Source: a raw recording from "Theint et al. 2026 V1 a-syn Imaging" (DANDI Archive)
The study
Lewy body dementias involve alpha-synuclein aggregates in cortical neurons and impaired visual perception. Thy1-jRGECO1a mice were injected in primary visual cortex (V1) with alpha-synuclein pre-formed fibrils, which seed aggregates, or a control solution, and imaged awake through a cranial window over the following months.

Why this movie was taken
It is one of many recordings, of spontaneous or visually evoked activity, made to follow neurons over time. Here: awake, head-fixed, 1 month after injection, upper layers of V1; fibrils or control is not stated. Two-photon imaging of the red calcium indicator jRGECO1a, which brightens when neurons and their processes fire; it does not report aggregates. Left: fluorescence. Right: dF/F of the same field against each pixel's 30th percentile in the clip, black 0% to white +69%; faint flickering grain is photon noise. By protocol, gratings in one of 8 directions were shown to the opposite eye for 1 s, with 3 s of gray between; onsets and directions are not in the file. Clip 0 to 59.6 s, 150 frames, about 0.4 s each (4 raw frames averaged), an excerpt from a longer recording. Pixels 1.1 µm. Rigidly aligned (largest shift 10 raw px); motion in depth remains; bleaching uncorrected. The clip was not chosen for its content and may be uneventful.

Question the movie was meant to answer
Which cells or processes in this field change in fluorescence during grating presentation, when, and how strongly?

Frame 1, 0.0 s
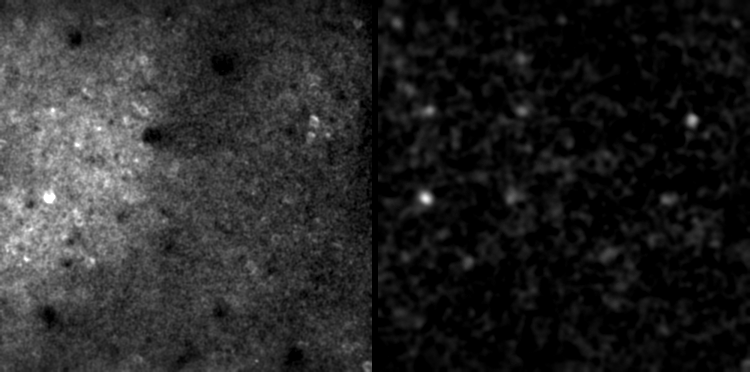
This is a plane of upper-layer mouse V1, where excitatory neurons sit in a dense felt of dendrites and axons threaded by blood vessels. Thy1-jRGECO1a labels mainly pyramidal cells. Spikes open voltage-gated calcium channels, and the calcium that enters brightens the indicator. In lightly anesthetized Thy1-jRGECO1a mice that signal halves in about 0.15 s once a response ends [PMC6181368], so each 0.4 s frame blurs individual spikes and a short burst can be gone a frame later. Many mouse V1 neurons are orientation- or direction-tuned, so a given grating should recruit only a sparse subset. The recording asks which cells respond, as a baseline for whether seeded alpha-synuclein alters firing; aggregates themselves are not visible here.

The network is now mostly quiet, with a few cells active. A compact, soma-sized cell in the brighter neuropil has the strongest signal, near the top of the dF/F scale, and one member of a small group of neurons across the field is also clearly raised. Several weaker spots, one overlying ring-like somata, suggest modest calcium elevations. The rings are probably cytoplasmic indicator around dimmer nuclei, and the dark round gaps are probably vessels. The neuropil shows no coordinated rise. These signals could be a grating response, its decaying tail or spontaneous firing; one frame without stimulus times cannot tell.

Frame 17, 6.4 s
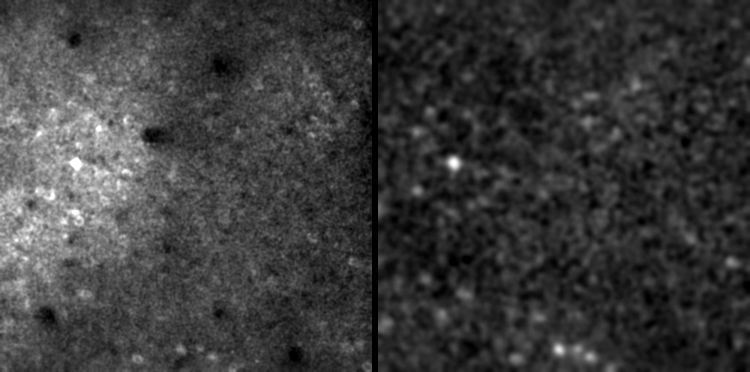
Activity passes from one small set of neurons to another, as expected of sparse V1 firing. The cell that led at the start is back near baseline by 1.2 s, when a different soma tops the dF/F scale. That soma stays near the top until 2.0 s and is weak by 2.4 s. Because this indicator's signal halves in roughly 0.15 to 0.4 s [PMC6181368; PMC4846379], it probably kept spiking for about a second.

At 2.4 s another soma in the brighter region reaches the top of the scale as neuropil rises, and both fall by 3.2 s, when nearly the whole field is quiet. By 4.4 s several neurons there are raised together, including a weaker return of the earlier soma; one of them stays raised at 5.2 s. At 6.4 s a new neuron is strongest, a cluster of ring-shaped somata far from it is active, and the neuropil rises by about a tenth across the field. The two neuropil peaks lie 4.0 s apart, the protocol's stimulus interval. That makes shared visual drive plausible, with arousal or movement as alternatives, but two peaks cannot establish it.

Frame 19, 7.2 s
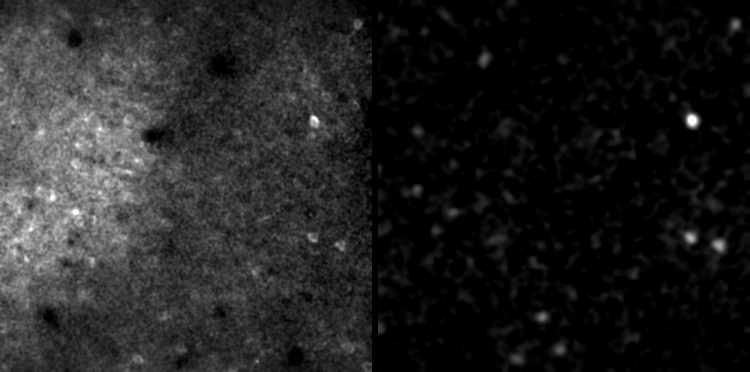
Firing moves to a different set of neurons on the far side of the field. The soma that led at 6.4 s is clearly weaker at 6.8 s, while a neighbour briefly rises beside it; by 7.2 s both are near baseline, and the distant ring-shaped cluster has faded to weak spots. A neuron in the dimmer region meanwhile goes from no visible response at 6.8 s to the top of the dF/F scale at 7.2 s, probably from a burst of spikes. Of two moderately active cells below it, one was already climbing at 6.8 s, so the group did not start together.

The neuropil falls back in two steps, most sharply by 7.2 s, repeating the fall between 2.4 and 3.2 s one stimulus interval earlier. Shared input that ends would do this, because the indicator decays quickly. Vessels and ring-shaped somata stay as sharp as before, so a change of depth has little support. The new cells rise against the drop, which points to their own firing. A grating may have driven the shared rise, but two cycles cannot prove it.

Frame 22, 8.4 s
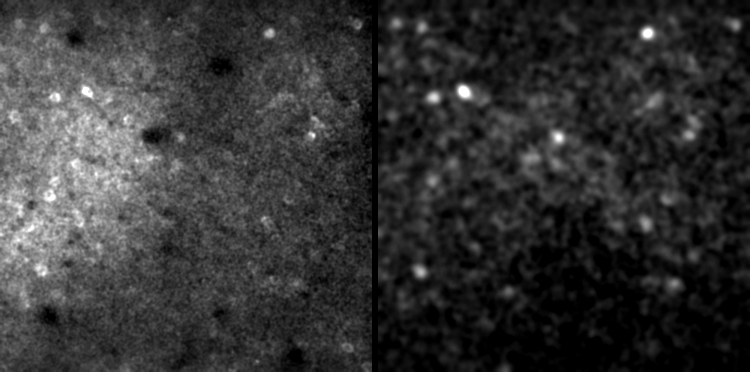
Firing shifts from one dominant neuron to a scattered group, while a shared neuropil signal builds. The neuron that led at 7.2 s stays near the top of the dF/F scale at 7.6 s, remains strong at 8.0 s and is weak by 8.4 s, so it probably kept spiking before calcium cleared. Its two companions have already faded by 7.6 s.

By 8.4 s, a soma in the brighter region tops the scale after a weak rise at 8.0 s, with a neighbour beside it. A cell next to a vessel strengthens from a faint signal, and one farther away appears abruptly. Their staggered rises fit sparse recruitment.

Neuropil climbs over the upper and central field but hardly in the lowest part, suggesting regional input. This rise comes 2.0 s after the 6.4 s peak, halfway between peaks if the 4.0 s spacing of those at 2.4 and 6.4 s continues. It is therefore less likely to be the same response, and spontaneous or state-linked input is the better guess. Group activity alone, as at 4.4 s, cannot mark a grating.

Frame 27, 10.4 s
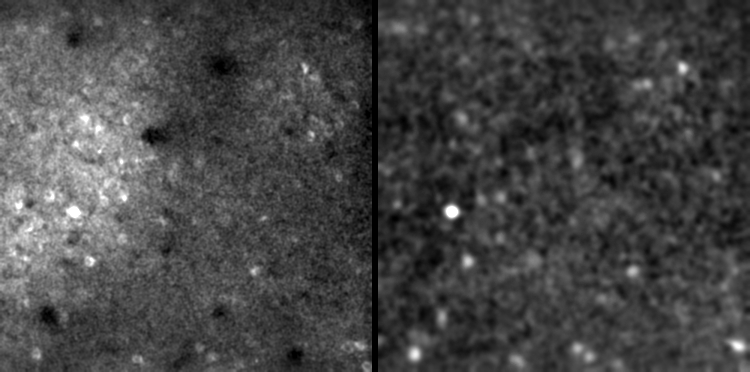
Firing passes through single neurons one after another, then spreads into a field-wide rise that falls on the stimulus interval. The shared neuropil signal of 8.4 s drops by 8.8 s, while the leading soma and the cell beside the vessel stay bright and fade over the next frames, so they probably kept spiking after the shared input ended. One of a pair of ring-shaped somata across the field peaks at 9.2 s. A neuron on the other side of the vessel climbs from a modest signal to the top of the scale at 9.6 s, then is near baseline by 10.4 s, as a short burst would produce.

At 10.0 s two nearby somata rise together, but only one reaches the top of the scale at 10.4 s, so even neighbours differ in drive. It is the soma that led at 2.4 s. Several somata along the lower edge brighten then, with neuropil raised by more than a tenth everywhere. Neuropil peaks at 2.4, 6.4 and 10.4 s are each 4.0 s apart, with the weaker, regional rise of 8.4 s between them. A repeating visual drive is now the simplest explanation, though onset times are missing.

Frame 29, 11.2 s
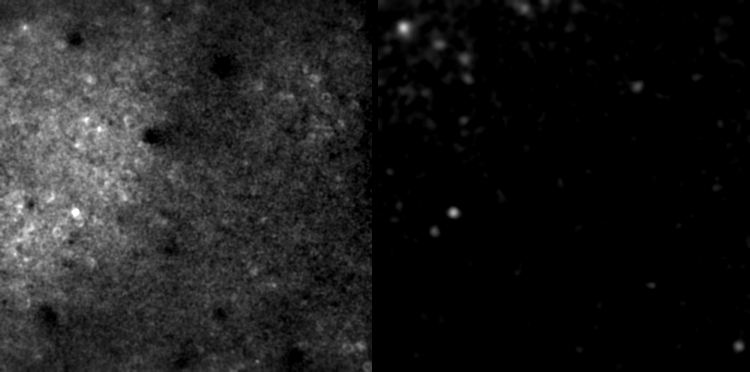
Activity first continues in a sparse set of neurons, then the whole field dims. At 10.8 s the leading soma is still at the top of the dF/F scale, so it likely kept spiking. A cell near the lower edge is equally strong, having already risen by 10.4 s, and one in a far corner of the brighter region jumps up. Among the distant ring-shaped somata, one brightens as its neighbour fades. These opposing changes, with neuropil already falling, favour cell-specific firing.

By 11.2 s the field has lost about an eighth of its fluorescence in 0.4 s and most of it lies below baseline, while neuropil in that far corner stays raised. Calcium clearance after a shared response should return the tissue to baseline, not far under it. Vessels and ring-shaped somata keep their outlines, so a shift out of the plane has little support; less light reaching or leaving the tissue is a better guess. The fall comes 0.8 s after the neuropil peak, as at 3.2 and 7.2 s, so something tied to the 4 s cycle may contribute. The leader's drop to a moderate signal mixes its own decay with this shared loss.

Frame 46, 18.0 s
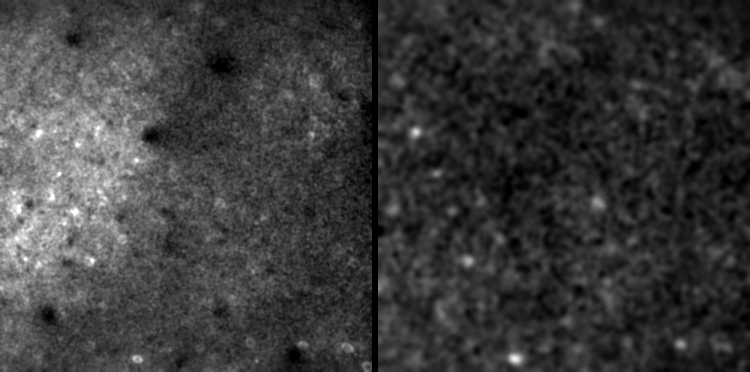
Firing continues in brief, cell-specific episodes while the field twice dims as a whole. By 12.0 s bright and dim tissue alike have lost about 15% of their fluorescence, yet vessels and somata keep their outlines. So even a loss suggests less light reaching or leaving the tissue, perhaps as the animal moves, rather than a new depth or a silent network. At 13.6 s a neuron near the far lower corner tops the dF/F scale, and it is near baseline by 14.4 s, which suits a short burst. The leader of 2.4 and 10.4 s then stands out strongly again amid raised neuropil, 4.0 s after its last peak.

By 15.6 s almost the whole field is below baseline once more, about 4 s after the first loss, and it recovers by 16.4 s. The rings along the lower edge dim with everything else.

At 18.0 s one lower-edge ring brightens well beyond its modest 16.8 s signal, and a soma in the brighter region also stands out, favouring real firing. Neuropil rises across the field with them, continuing the peaks at 2.4, 6.4, 10.4 and 14.4 s. A response locked to the gratings is now likely, though the onsets are unknown.

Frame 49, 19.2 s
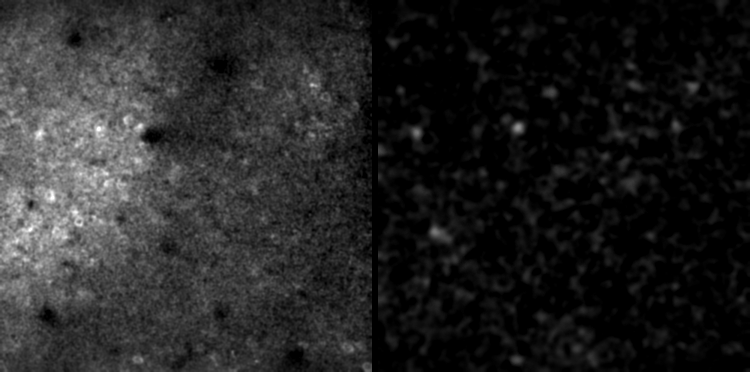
Two neurons' calcium responses run down at different rates after the shared rise, while other cells appear only briefly. The lower-edge ring weakens stepwise from 18.0 s and is faint by 19.2 s, though still outlined. The soma in the brighter region instead stays near the top of the dF/F scale through 18.8 s and is moderate at 19.2 s. With an indicator that halves within a few tenths of a second, both slow declines point to spiking that tapered off, longer in the second cell.

At 18.4 s two neurons in the dimmer region brighten together, but both are lost by 18.8 s. A loss that fast fits the end of a short burst.

Neuropil stays high at 18.0 and 18.4 s, then drops to near baseline by 19.2 s, as it did within about a second of the earlier peaks. A cell beside the central vessel and one lower in the brighter region rise against this drop, so both are probably firing on their own. They may be spontaneously active, or respond late or to the return of gray; without onset times these cannot be told apart.

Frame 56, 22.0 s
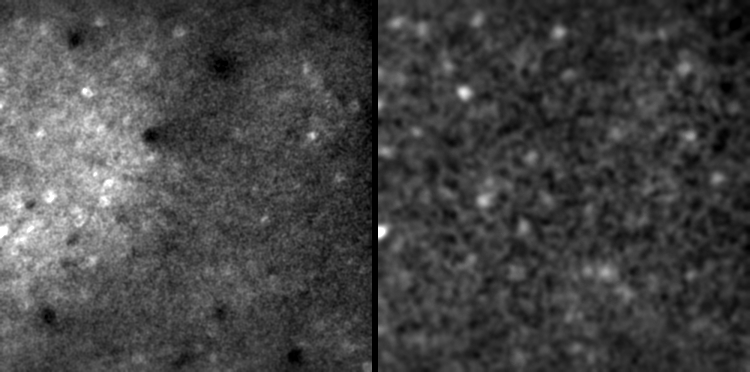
Individual neurons fire in separate episodes before another field-wide rise on the 4 s interval, this time blurred by tissue movement. The cell beside the central vessel reaches the top of the dF/F scale at 19.6 s while its neighbours' outlines hold, so it is firing. A soma at the lower border of the brighter region appears abruptly with it but stays strong at 20.0 s, when the vessel-side cell is already moderate, so the two spiked for different times.

By 20.8 s the field has dropped to about baseline. A soma cut by the field's edge is at the top of the scale by 21.2 s and remains there at 22.0 s despite large neuropil changes, suggesting sustained spiking, although movement across the edge could contribute.

At 22.0 s another upper soma appears strongly as neuropil rises steeply. Structures are visibly smeared in this frame, so the tissue moved while it was recorded, which also blurs the lower-edge rings. The rise follows those at 14.4 and 18.0 s at about 4 s each; the small rise at 20.0 s is far weaker. The timing favours grating-linked drive, with stimulus-linked movement as a partial alternative.

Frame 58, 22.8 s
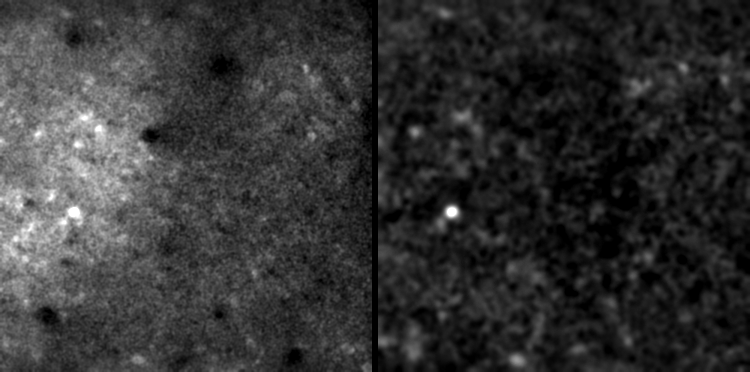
One neuron in the brighter region now dominates, firing while the surrounding tissue dims. It has no clear response at 22.0 s, nears the top of the dF/F scale at 22.4 s and is stronger still at 22.8 s, while neuropil falls in two steps. A rise against that drop, sustained over two frames, probably reflects a burst of spikes. This is the soma that led at 2.4, 10.4 and 14.4 s, and its new peak comes about 8 s after the last, again close to a multiple of the stimulus interval.

The upper soma and the edge soma both vanish by 22.4 s. The indicator can decay that quickly once spiking stops, but the tissue is still smeared by movement in this frame, so the edge soma may also have been carried out of the field. A cell in the dimmer region and another beside a lower vessel brighten only at 22.4 s and are weaker by 22.8 s, when the image is sharper, so movement may have shaped those too. A lower-edge soma is moderately raised at 22.8 s. One dominant cell could be grating-driven or spontaneous, but its recurring timing favours the gratings.

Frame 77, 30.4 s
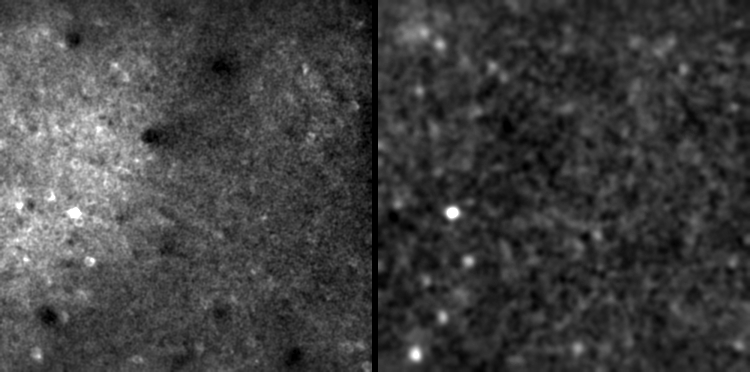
One neuron keeps firing at the grating interval, the clip's best evidence so far for a stimulus-locked response. The dominant cell of 22.8 s is lost by 24.0 s, strong at 26.0 to 26.8 s, does not stand out at 28.0 or 29.2 s, and tops the dF/F scale at 30.4 s. With its earlier peaks at 2.4, 10.4, 14.4 and 22.4 to 22.8 s, it recurs near multiples of 4 s. If gratings drive it, successive directions would suggest broad tuning.

Neuropil peaks near 2.4, 6.4, 10.4, 14.4, 18.0, 22.0, 26.4 and 30.4 s, with smaller rises between. In other mice V1 neuropil answers gratings more reliably than nearby somata do [PMC5519560]. The ring touching the dominant soma keeps its outline as that soma comes and goes, so refocusing is a weak explanation. Stimulus-linked arousal or movement could still add to the rhythm.

Other cells break it. An upper soma and several distant neurons are active at 24.0 s, and a neighbour of the dominant cell at 28.0 s, all between the peaks, so they fire spontaneously or in the gray interval. At 30.4 s several lower neurons are raised, one strongly. Missing onsets leave the response delay and preferred directions unknown.

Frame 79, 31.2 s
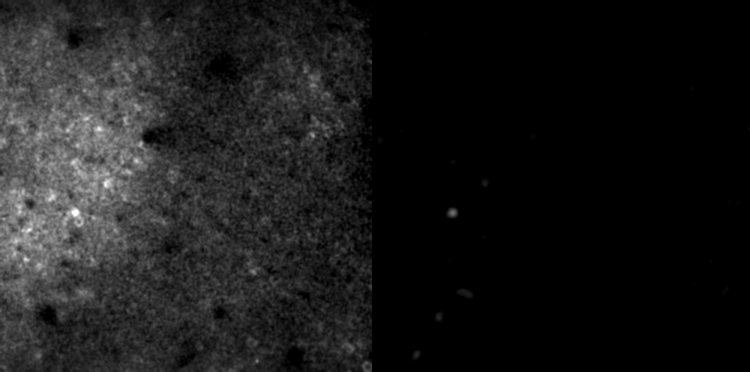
The dominant neuron's calcium outlasts a field-wide fall in fluorescence, while its companions fade sooner. At 30.8 s it stays at the top of the dF/F scale although neuropil has already dropped. By 31.2 s it is only moderate, but still stands clear of a field almost entirely below baseline. A signal kept while everything around it dims belongs to this cell, and because the indicator decays within a few tenths of a second, its spiking probably lasted until about 30.8 s. How fast it then decayed cannot be read through the shared loss.

The strong lower neuron is already moderate at 30.8 s and weak by 31.2 s, as a shorter or earlier burst would be.

Between these frames the field loses about 15% of its fluorescence, starting 0.8 s after the neuropil peak, as at 11.2 and 27.2 s. Somata and vessels stay as sharply outlined as before, so the tissue has probably not left the plane. Less light reaching or leaving it, perhaps with a movement that follows the gratings, fits better than network silencing.

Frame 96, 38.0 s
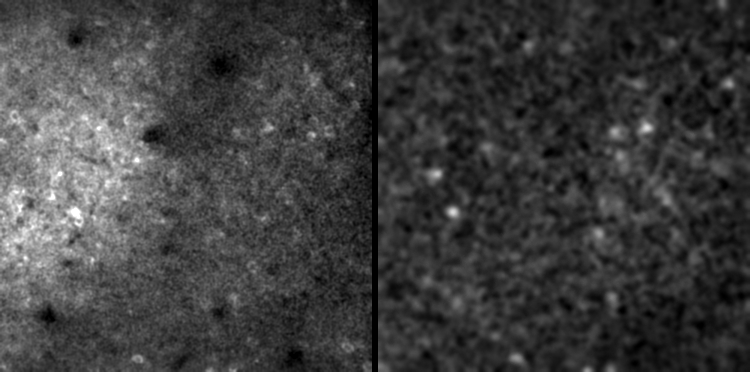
The dominant neuron responds again on the 4 s interval, weakly and then strongly, once the tissue has regained its brightness. From 31.2 to 32.4 s bright and dim tissue alike sit about 14% below their usual fluorescence, then return within one frame at 32.8 s with unchanged outlines. Loss and recovery this even and abrupt suggest light being cut off and restored, not a silent network. The dominant cell reappears moderately at 34.4 and 34.8 s, does not stand out at 35.6 or 36.8 s, and nears the top of the scale at 38.0 s, extending the sequence from 22.8, 26.4 and 30.4 s. Neuropil is raised with it, strongly at 38.0 s.

An upper soma does the opposite, strong at 33.6 and 36.8 s, moderate at 35.6 s and absent at 34.4 and 38.0 s. It may fire on its own or prefer the gray interval; vessels and neighbouring rings keep their outlines, so two alternating depths have little support.

At 38.0 s a pair of somata in the dimmer region and another in the brighter region rise above the raised neuropil, favouring cell-specific firing. The rhythm makes a grating-locked response likely; its tuning cannot be read.

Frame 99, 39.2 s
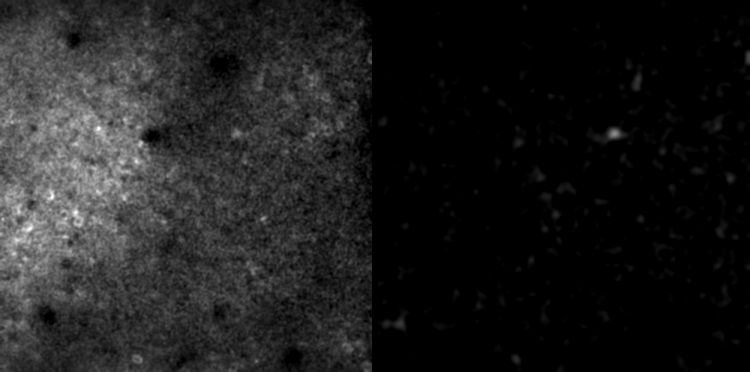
One neuron in the dimmer region now takes over from the dominant cell and keeps its signal longest, probably because it fired a longer or later burst. It is one of the pair raised at 38.0 s. It reaches the top of the dF/F scale at 38.4 s, stays there at 38.8 s and is moderate at 39.2 s, while its partner is lost by 38.4 s. The dominant cell is still strong at 38.4 s, weak by 38.8 s and gone by 39.2 s.

Neuropil peaks at 38.4 s, about 17% above baseline and 8.0 s after the 30.4 s peak, mainly over the upper and brighter regions, then partly falls. Several somata in both regions and one at the field's edge stand out at 38.8 s despite that drop, so they are probably firing late in the same cycle.

By 39.2 s nearly the whole field is below baseline, 0.8 s after the peak, repeating the timing of the loss at 31.2 s. Rings and vessels stay outlined, so less light reaching or leaving the tissue is likelier than a shift in depth or network silencing. The shared peak fits the grating cycle, but no cell's direction preference can be assigned.

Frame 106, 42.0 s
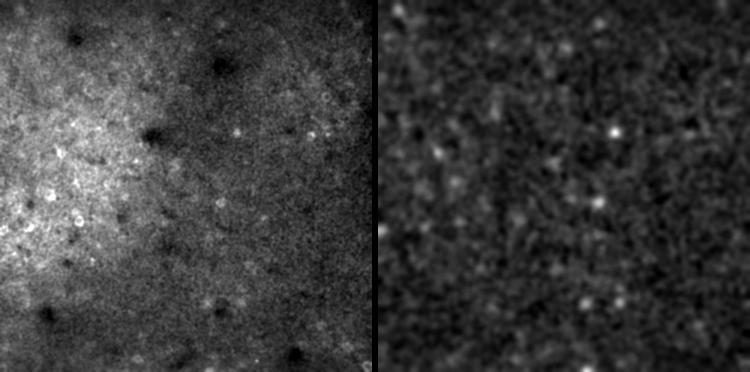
The tissue recovers slowly from a field-wide loss, and a neuron seen in the last cycle then returns. At 39.6 and 40.0 s almost no dF/F remains, yet ring-shaped somata are still outlined and bright and dim tissue have lost a similar fraction, so less light reaching or leaving the tissue explains this better than network silence. Signal returns from 40.4 s, dips at 40.8 s and then climbs, first in the lower field and last in the upper brighter region. The loss at 35.2 s also began in the lower field, so whatever dims the tissue seems to sweep across it, although regional input could add to the recovery.

Cells appear in turn: a few lower somata in the brighter region by 40.8 s, then an upper soma at 41.6 s that is lost by 42.0 s. At 42.0 s the dimmer-region neuron that outlasted the others at 38.0 to 39.2 s is again near the top of the scale, with another below it and a pair flanking a lower vessel. Standing well above raised neuropil, they are probably firing. The neuron's return after 4 s, with the neuropil, suggests that it responds to successive gratings.

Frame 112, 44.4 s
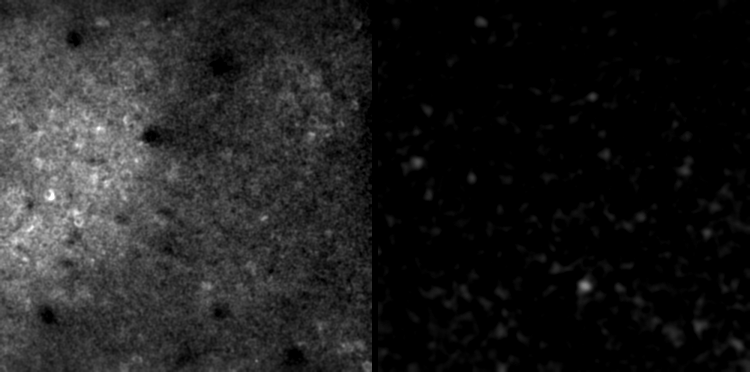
Firing passes from the dimmer-region neuron through the dominant neuron to a group of lower neurons, one of which holds its signal longest. Neuropil peaks at 42.4 s, 4.0 s after the 38.4 s peak, then falls unevenly while the dimmer-region neuron fades. At 42.8 s the dominant neuron of the brighter region is at the top of the dF/F scale, about 4 s after its last response, and it is lost by 43.2 s. The indicator decays fast enough for that, so a short burst explains it.

At 43.2 s two central somata, a pair just above the lower vessel and two cells in the lower corner are bright together, with neuropil raised mainly around them. This could be a local ensemble. The vessel pair differs from the one flanking it at 42.0 s. One member stays strong through 44.0 s and is moderate at 44.4 s, while its partner fades sooner, which favours longer spiking.

By 44.4 s nearly all dF/F is gone, although somata remain outlined, so lost light is likelier than silencing. This loss comes about 1 s later in the cycle than those at 31.2, 35.2 and 39.2 s, so the losses follow the 4 s rhythm only loosely.

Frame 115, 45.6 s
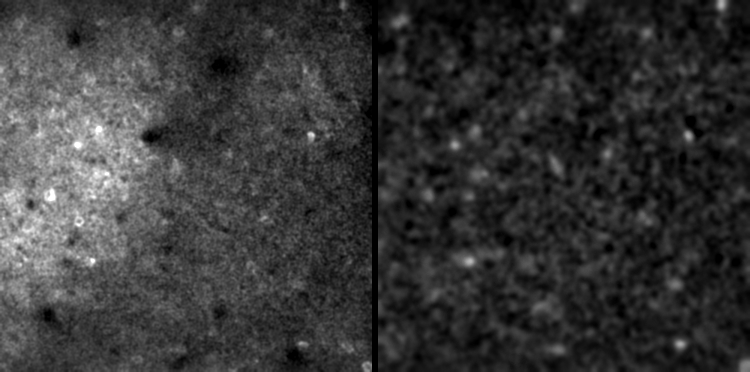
The tissue recovers from the field-wide loss, and one lower-corner neuron fires as it does. At 44.8 s almost no dF/F remains except weak signal low in the field, where the persistent soma above the lower vessel is still fading. Signal then returns through the lower and central field by 45.2 s and the upper field by 45.6 s. This repeats the uneven recovery after 40.0 s, so the light returns in the same order, low field first. Regional input could still contribute.

At 45.2 s a soma beside the vessel near the lower edge jumps to the top of the scale, then is moderate by 45.6 s while the field still rises. It was one of the lower-corner cells active at 43.2 and 43.6 s, so this looks like a second brief burst from an active neuron. By 45.6 s a lower soma in the brighter region and one among the distant rings are raised. The modest, widespread rise comes about 3 s after the 42.4 s peak, so it looks more like recovery than a grating response.

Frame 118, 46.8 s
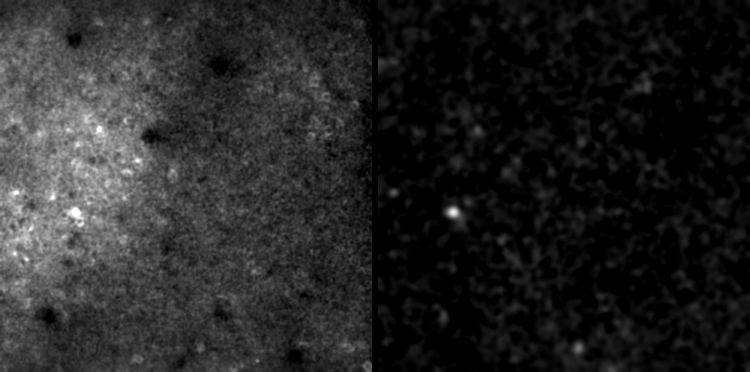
The dominant neuron fires again against a falling background, its next response on the 4 s interval. It is not distinct in dF/F at 46.0 s, weakly raised at 46.4 s and near the top of the scale at 46.8 s, while the ring-shaped soma touching it stays outlined and barely changes. Two rising steps suggest a burst still adding calcium, and the steady neighbour makes refocusing an unlikely explanation. This is the soma that peaked at 38.0 and 42.8 s, so its peaks are now separated by 4 to 5 s.

The rest of the field drops close to baseline by 46.0 s, regains a little at 46.4 s and falls again. The cells raised at 45.6 s, beside the lower vessel and among the distant rings, are lost or faint by 46.0 s, as short bursts would be. A lower-edge soma holds a modest signal throughout.

The neuropil bump at 46.4 s comes 4.0 s after the 42.4 s peak but is far smaller, so the shared response varies strongly from cycle to cycle while this neuron still answers. Different grating directions or the animal's state could cause that.

